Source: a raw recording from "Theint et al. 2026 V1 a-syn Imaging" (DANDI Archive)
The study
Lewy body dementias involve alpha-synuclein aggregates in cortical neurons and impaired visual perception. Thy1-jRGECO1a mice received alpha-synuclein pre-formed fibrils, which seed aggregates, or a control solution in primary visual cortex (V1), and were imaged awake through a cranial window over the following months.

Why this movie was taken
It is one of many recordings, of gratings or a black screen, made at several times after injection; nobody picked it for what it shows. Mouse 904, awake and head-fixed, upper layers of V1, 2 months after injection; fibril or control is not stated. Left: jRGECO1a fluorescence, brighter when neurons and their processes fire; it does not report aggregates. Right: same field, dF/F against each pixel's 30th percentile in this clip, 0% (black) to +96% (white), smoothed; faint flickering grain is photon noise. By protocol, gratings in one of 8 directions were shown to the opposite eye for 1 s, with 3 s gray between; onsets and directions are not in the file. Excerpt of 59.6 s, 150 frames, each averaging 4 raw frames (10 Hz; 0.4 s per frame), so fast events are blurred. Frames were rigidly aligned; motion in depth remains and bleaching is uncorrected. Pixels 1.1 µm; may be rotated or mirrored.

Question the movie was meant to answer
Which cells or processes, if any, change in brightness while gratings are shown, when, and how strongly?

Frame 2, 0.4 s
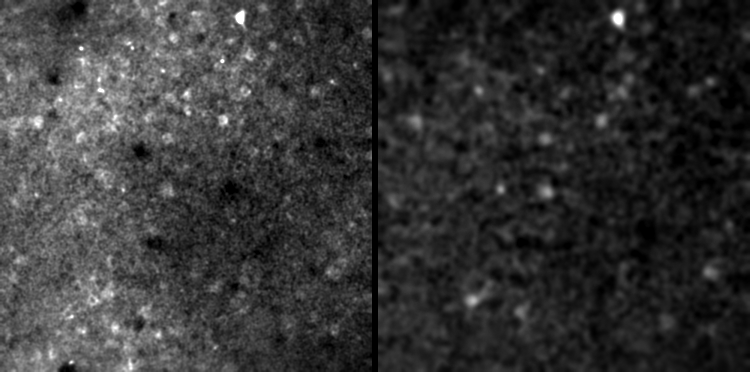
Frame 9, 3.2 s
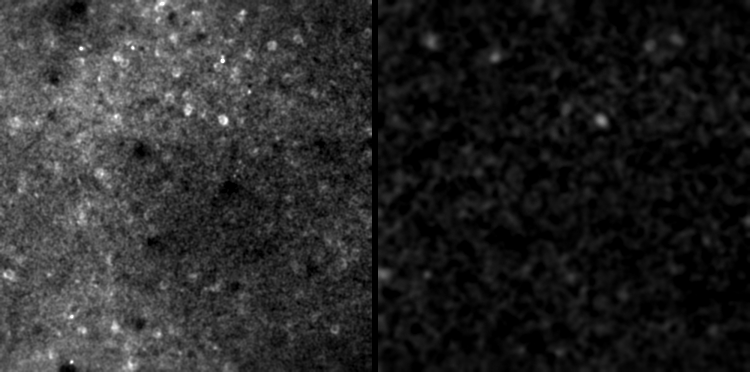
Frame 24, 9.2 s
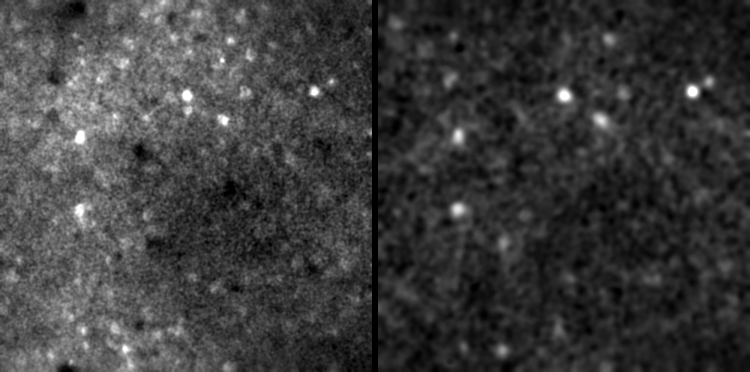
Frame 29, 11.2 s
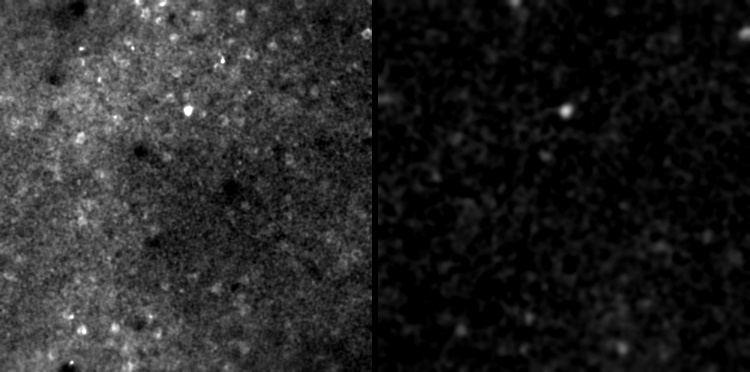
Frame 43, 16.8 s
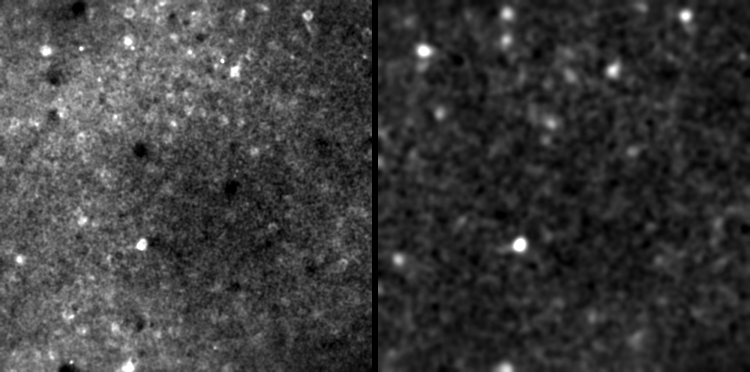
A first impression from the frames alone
One neuron joins many recruitments although most of the active set changes. Seen: a soma at the same position is raised at 0.4 (weak), 1.6, 3.2, 9.2, 20.0-20.4, 22.0, 30.0, 37.2 and 42.0 s, with faint remnants at 21.2 and 30.4 s. The notes describe several of these without linking them and stress turnover. It is not clear in the broad frames at 16.8, 24.8, 32.8 or 57.2 s, nor after about 44 s. Inference: it may be broadly tuned or strongly coupled to the population, or respond to a subset of directions. The later silence could be adaptation, a state change or the small depth shift at 42.4-43.6 s.

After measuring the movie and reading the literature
One very active neuron, not a special one
One nerve cell in the mouse visual cortex lit up in about 8 of 16 visual stimulus cycles, more than almost all of 123 active neighbours, but that is not reliably beyond what the busiest cell in a field would reach by chance, equally busy cells turn up in five of five other recordings, and its later quiet is shared by many cells.

What cannot be tested comes first: the file holds no stimulus directions, onsets or behaviour, so why this neuron fires when it does is open.

The neuron is real: one ring-shaped soma with a separate neighbour. It brightens at all 12 listed times, and the stated absences at 16.8, 24.8 and 32.8 s hold. The reader missed its largest rise, 36.4 s (+78%). Silence after 44 s is too strong; weaker rises follow, the clearest at 53.6 s.

Active-cell counts rise and fall every 3.99 s, as the protocol predicts, and not under a black screen in the same mouse. Several listed recruitments are therefore parts of one cycle. By cycle the cell is active in 8 or 9 of 16 windows and strong in about six.

Among 123 active cells it is third for cycles joined and fifth for correlation with the rest, and first or tied first for population events joined. Is it more than the busiest cell one would find anyway? For cycles, some cell reaches its score in 15% of shuffles; for coupling, in 36%. Its joining given its own activity is borderline (p=0.05, uncorrected). This does not mean all cells are equal: in five of five other movies the leading cell joins more cycles than evenly dealt activity allows, and here 24 of 123 cells are coupled beyond all their whole-cycle shifts, against 8 expected. Unequal participation is real and general; this cell is one example.

Its coupling is not just shared stimulus timing (0.32 remains after the average cycle is removed), but its own locking to the cycle is slightly below the median cell's, which counts against a simple broadly tuned driver. Shared arousal or shared preferences would fit; neither was measured.

The late quiet is shared: 11 of 23 heavy cells nearly stop, against 4 expected. Focus does not explain it, since field sharpness is the same before and after. A slow brightness decline or the short excerpt may contribute. The cell's coupling was, if anything, higher late (r 0.58).

At 6 months the same soma is found in two of two movies, active but ordinarily coupled. Three of the six most coupled matched cells changed likewise.

The source paper could not be opened. The nearest paper opened, PMC7224697, already shows widely varying population coupling in thousands of mouse visual neurons. What remains is a description of one very active cell, with nothing of substance left as new.

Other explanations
1. Special hub cell. For: r 0.40, residual r 0.32, joins most events. Against: p=0.36 after correcting for selection; ordinary coupling at 6 months. Test needed (connectivity or perturbation) cannot be run. About 5%.

2. Narrow tuning with a repeated direction. For: weak 4-s locking and only about 6 strong cycles. Against: active in 8-9 of 16 windows, where one direction in 8 predicts about 2 and one orientation about 4; but some events may be spontaneous. Needs the direction log, not available. About 10%.

3. Overlapping cells, neuropil or motion. Against: ring shape, local subtraction, separate neighbour. Under 5%.

4. Focus loss explains the late quiet. For: template match dips to 0.76 at frames 108-109. Against: it recovers (0.865 early, 0.857 late); field sharpness is 0.847 before and 0.850 after, and early and late mean images correlate at 0.99. About 5%.

5. Effect of fibrils: untestable; treatment not stated, sensor blind to aggregates.

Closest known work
Nearest: PMC7224697 (opened in passages). Allen Brain Observatory calcium imaging, 15,281 mouse visual cortex neurons: population coupling varies widely, is anticorrelated with orientation selectivity, and highly coupled cells change orientation preference more. Same: some V1 cells are far more population-coupled than others. Differs: one cell, one minute, no stimulus log. Nothing of substance is left as new.

PMC13171287 (opened in passages): macaque V1/V4 choristers and soloists as a continuum, coupling partly condition-dependent. Same idea, other species and method.

PMC8376248 (opened in passages): mouse layer 2/3 ensembles with stable and transient cells across weeks. Similar theme; formal ensembles.

PMC6557841 (opened in passages): network coupling by cell type in mouse V1.

PMC9481246 (opened, one passage): behavioural modulation of mouse visual responses; relevant to the late quiet, not this case.

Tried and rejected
- My first draft said the busiest cell is simply expected by chance in every recording. Too strong: on cycles joined, evenly dealt activity is rejected in 5 of 5 other movies, and on active frames the top cell passes the null 95% point in 3 of 5 (27 v 26, 28 v 22, 25 v 23). The chance statement is now limited to this cell.
- It also had no null for the coupling maximum; run now: p=0.36 here, but in 3 of the 5 other movies (other3, other4, other5) the top r exceeds both 95% limits.
- Coupling lost by 6 months as regression to the mean alone: not shown; coupling is partly kept under gratings (rho 0.48, 29 cells) but not against the black-screen movie (rho -0.06, 27 cells).
- 32-s repetition: none (0.05).
- Plain circular-shift null for joining (none of 141 shifts reached 8): ignores cycle locking and selection, replaced.
- PROCESSING: averaging 4 raw frames (0.4 s) blurs onsets and merges spikes but cannot make repeated ring-shaped rises in one soma. 8-bit clipping caps 20.4 s. Per-clip baseline and bleaching can shift thresholds; the field's fluorescence drifts down, which may add to the late drop. The one-minute excerpt (600 of 1,500 raw frames) could by itself make one cell look dominant or late-silent; not testable from this file.

